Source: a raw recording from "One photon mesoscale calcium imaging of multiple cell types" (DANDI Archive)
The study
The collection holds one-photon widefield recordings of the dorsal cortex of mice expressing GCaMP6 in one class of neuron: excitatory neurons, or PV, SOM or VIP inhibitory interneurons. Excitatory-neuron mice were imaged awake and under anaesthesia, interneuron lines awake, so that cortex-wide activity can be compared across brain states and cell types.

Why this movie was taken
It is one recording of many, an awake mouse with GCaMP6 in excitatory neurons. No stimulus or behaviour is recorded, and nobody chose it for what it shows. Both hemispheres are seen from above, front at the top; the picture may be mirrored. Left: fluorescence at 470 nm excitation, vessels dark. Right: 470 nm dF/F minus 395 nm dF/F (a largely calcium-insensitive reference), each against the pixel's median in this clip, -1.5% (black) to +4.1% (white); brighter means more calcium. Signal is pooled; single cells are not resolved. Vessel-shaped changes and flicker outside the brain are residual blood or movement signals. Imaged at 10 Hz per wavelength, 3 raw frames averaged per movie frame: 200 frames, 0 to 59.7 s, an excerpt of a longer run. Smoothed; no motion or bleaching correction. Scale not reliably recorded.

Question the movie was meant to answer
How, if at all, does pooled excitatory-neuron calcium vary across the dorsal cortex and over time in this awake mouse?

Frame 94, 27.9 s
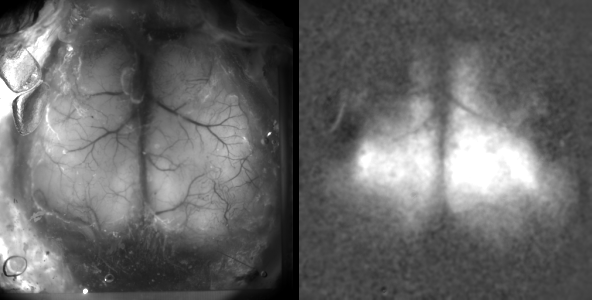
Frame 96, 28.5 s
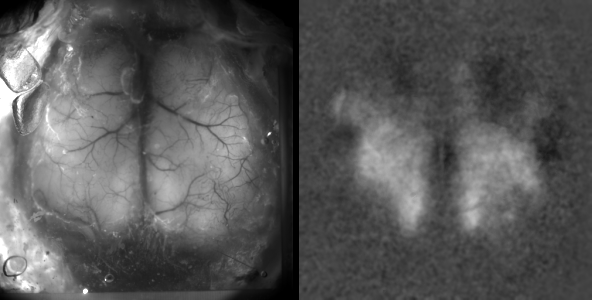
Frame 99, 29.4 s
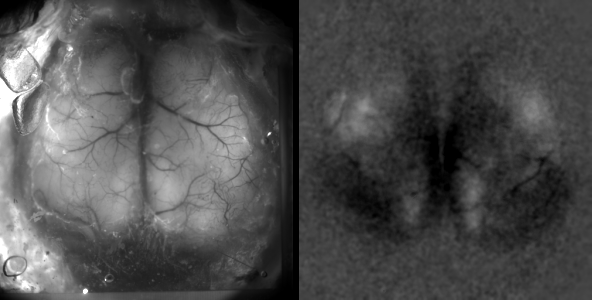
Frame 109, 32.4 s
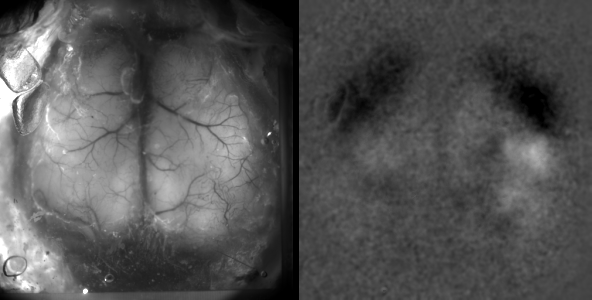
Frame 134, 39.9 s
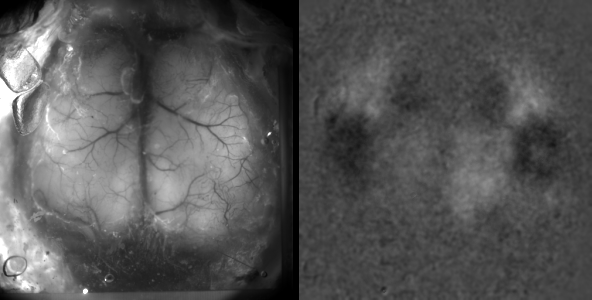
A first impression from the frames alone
Two large surges follow the same order of areas. Seen in frames: two events 13.8 s apart (27.9 and 41.7 s) share one order. Frontal and lateral cortex withdraws, central-parietal cortex rises to its peak within about 0.6 s, a posteromedial pair is left most active 0.6 s after the peak, and anterolateral activity follows at 1.2 to 1.8 s. In the second event the posteromedial pair is newly recruited rather than simply slower to decay, so the order is not just uneven decay. Inference: this could be a cortical relay, successive phases of one movement, or an arousal event. Two events cannot separate these.

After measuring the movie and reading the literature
Two matching cortical surges in one awake mouse
In one awake mouse, two large two-sided surges of cortical activity 13.8 seconds apart lit up nearly the same areas and faded through similar maps, with the inner back part of the cortex outlasting the centre, but what caused them, and whether that order is a general rule, cannot be told from two events without a record of behaviour.

The pattern rests on two events in one mouse. It was not found in four other movies, and no behaviour or electrical recording exists to say what caused it.

Most of the time this mouse shows small, shifting, mostly two-sided patches of excitatory calcium. Twice, 13.8 s apart, a much larger surge covers central and parietal cortex with a thin strip along medial frontal cortex (frames 94 and 140). Prominence is 4.3% and 3.6%, against 1.5% for the next central peak. Brain shift and outside-brain signal are negligible, and the 470 nm channel alone rises 2.5-3.1%, so the surges are very probably neural.

The events resemble each other closely: map correlation is 0.96 at the peak and at least 0.76 through 1.2 s, before a drop to 0.14 at 1.5 s and partial recovery. Either event used alone as a template finds the other as its best match elsewhere in the movie.

The posteromedial part of the order is moderate. The pair leads the centre at 1.2 s in both events and both hemispheres, but in event 1 the two tie at 0.6 s. In event 2 the pair does rise anew, yet the centre rises too, so this is a shared second pulse weighted to the pair. An excess this large occurs in 7% of random windows, but a centroid delay this long occurs in 27%. The delay keeps its sign under every blood correction tried and falls below one frame under the lagged one.

The other two parts are weak. Lateral dips as deep as those before the surges and anterolateral levels as high as those after occur in about a third of windows. The anterolateral phase disappears in event 2 with one correction and grows with another.

Averaging three frames cannot create the 1.2 s difference but hides any order within 0.3 s and blunts brief peaks. Subtracting a reference that itself falls by 3% could create or distort late differences. Choosing a 60 s excerpt limits the count to two, and the median baseline and display clipping affect size rather than order.

A repeated movement or startle is the likeliest cause, then a spontaneous motif; both are inference. An epileptiform event of the transgenic line is less likely but untested. Recurrent motifs around movement are already known (PMC12871110). What remains is one more example: a repeated surge with a modest posteromedial tail, not an established order of areas.

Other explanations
(1) Spontaneous recurring cortical motif or arousal event without movement, about 25%. For: motifs of this kind are published; global signal is higher after 41 s; weak matches to the peak map elsewhere (frames 163, 198). Against: the next central peak is only 0.34-0.42 of these two. Untested: pupil, video.
(2) Epileptiform-like event of the GCaMP6 line, about 10%. For: bilateral, stereotyped, outlier prominence, double-pulsed; the likely line (Slc17a7-Cre/Camk2a-tTA/Ai93, inferred from a related paper) had such events in 1 of 5 mice. Against: 2 in 60 s (0.03 Hz) versus >0.1 Hz, about 4% versus >10% dF/F, central-parietal rather than anterolateral. Untested: LFP. Averaging to 0.3 s lowers brief peaks, so amplitude and width are weak counter-evidence.
(3) Blood correction creates the order, about 10% for the order and near 0 for the surge. For: 395 nm falls about 3% while uncorrected central signal goes negative; the lagged model cuts the PM delay to 0.09-0.17 s. Against: the sign holds in 2 of 2 events under every correction tried, and PM rises in uncorrected 470 nm in event 2.
(4) A true relay from centre to posteromedial cortex, about 5%: untestable at 0.3 s with two events; both areas rise together at onset.
(5) Motion or illumination artefact, <1%: not supported.

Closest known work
Nearest: PMC12871110 (opened, passages): recurring cortex-wide motifs in awake mice during rest and spontaneous forepaw movement, including a parietal-retrosplenial one and a lateral-to-medial sensorimotor wave. Same: stereotyped bilateral sequences. Differs: 16 mice with tracked movement; no centre-then-posteromedial order in the passages read. Left as new: only the particular order in 2 events of 1 mouse.
PMC10120783 (opened, passages): cortex-wide activation at locomotion onset. Same: broad activation. Differs: treadmill, averaged; no such order read.
PMC5604087 (opened): stereotyped bilateral epileptiform flashes in GCaMP6 lines, 1/5 in Slc17a7;Camk2a-tTA;Ai93. Same: brief bilateral outliers. Differs: more frequent, larger, anterolateral.
PMC6814845 (opened, passages): hindlimb stimulation response spreading across cortex. Differs: evoked, voltage dye, tens of milliseconds.
PMC9671502 (opened, passages): stereotyped activity before self-initiated movement, limb cortex most informative. Differs: seconds-long, trial averages.

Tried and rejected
Motion and outside-brain flicker: rejected. Simple slow decay of PM: not sufficient, since fresh PM input remains after decay removal in 2 of 2 events, but the centre shows fresh input too. Single-weight correction swept 0-1.6 and lagged correction: surge survives, PM delay keeps its sign but shrinks, anterolateral phase changes with the model. General centre-to-PM delay in this movie: rejected, cross-correlation outside the two events peaks at zero lag. More examples among smaller peaks: 0 of 3; frames 111 and 118 have different maps. The 395 nm trace is rebuilt from 8-bit panels and is approximate.

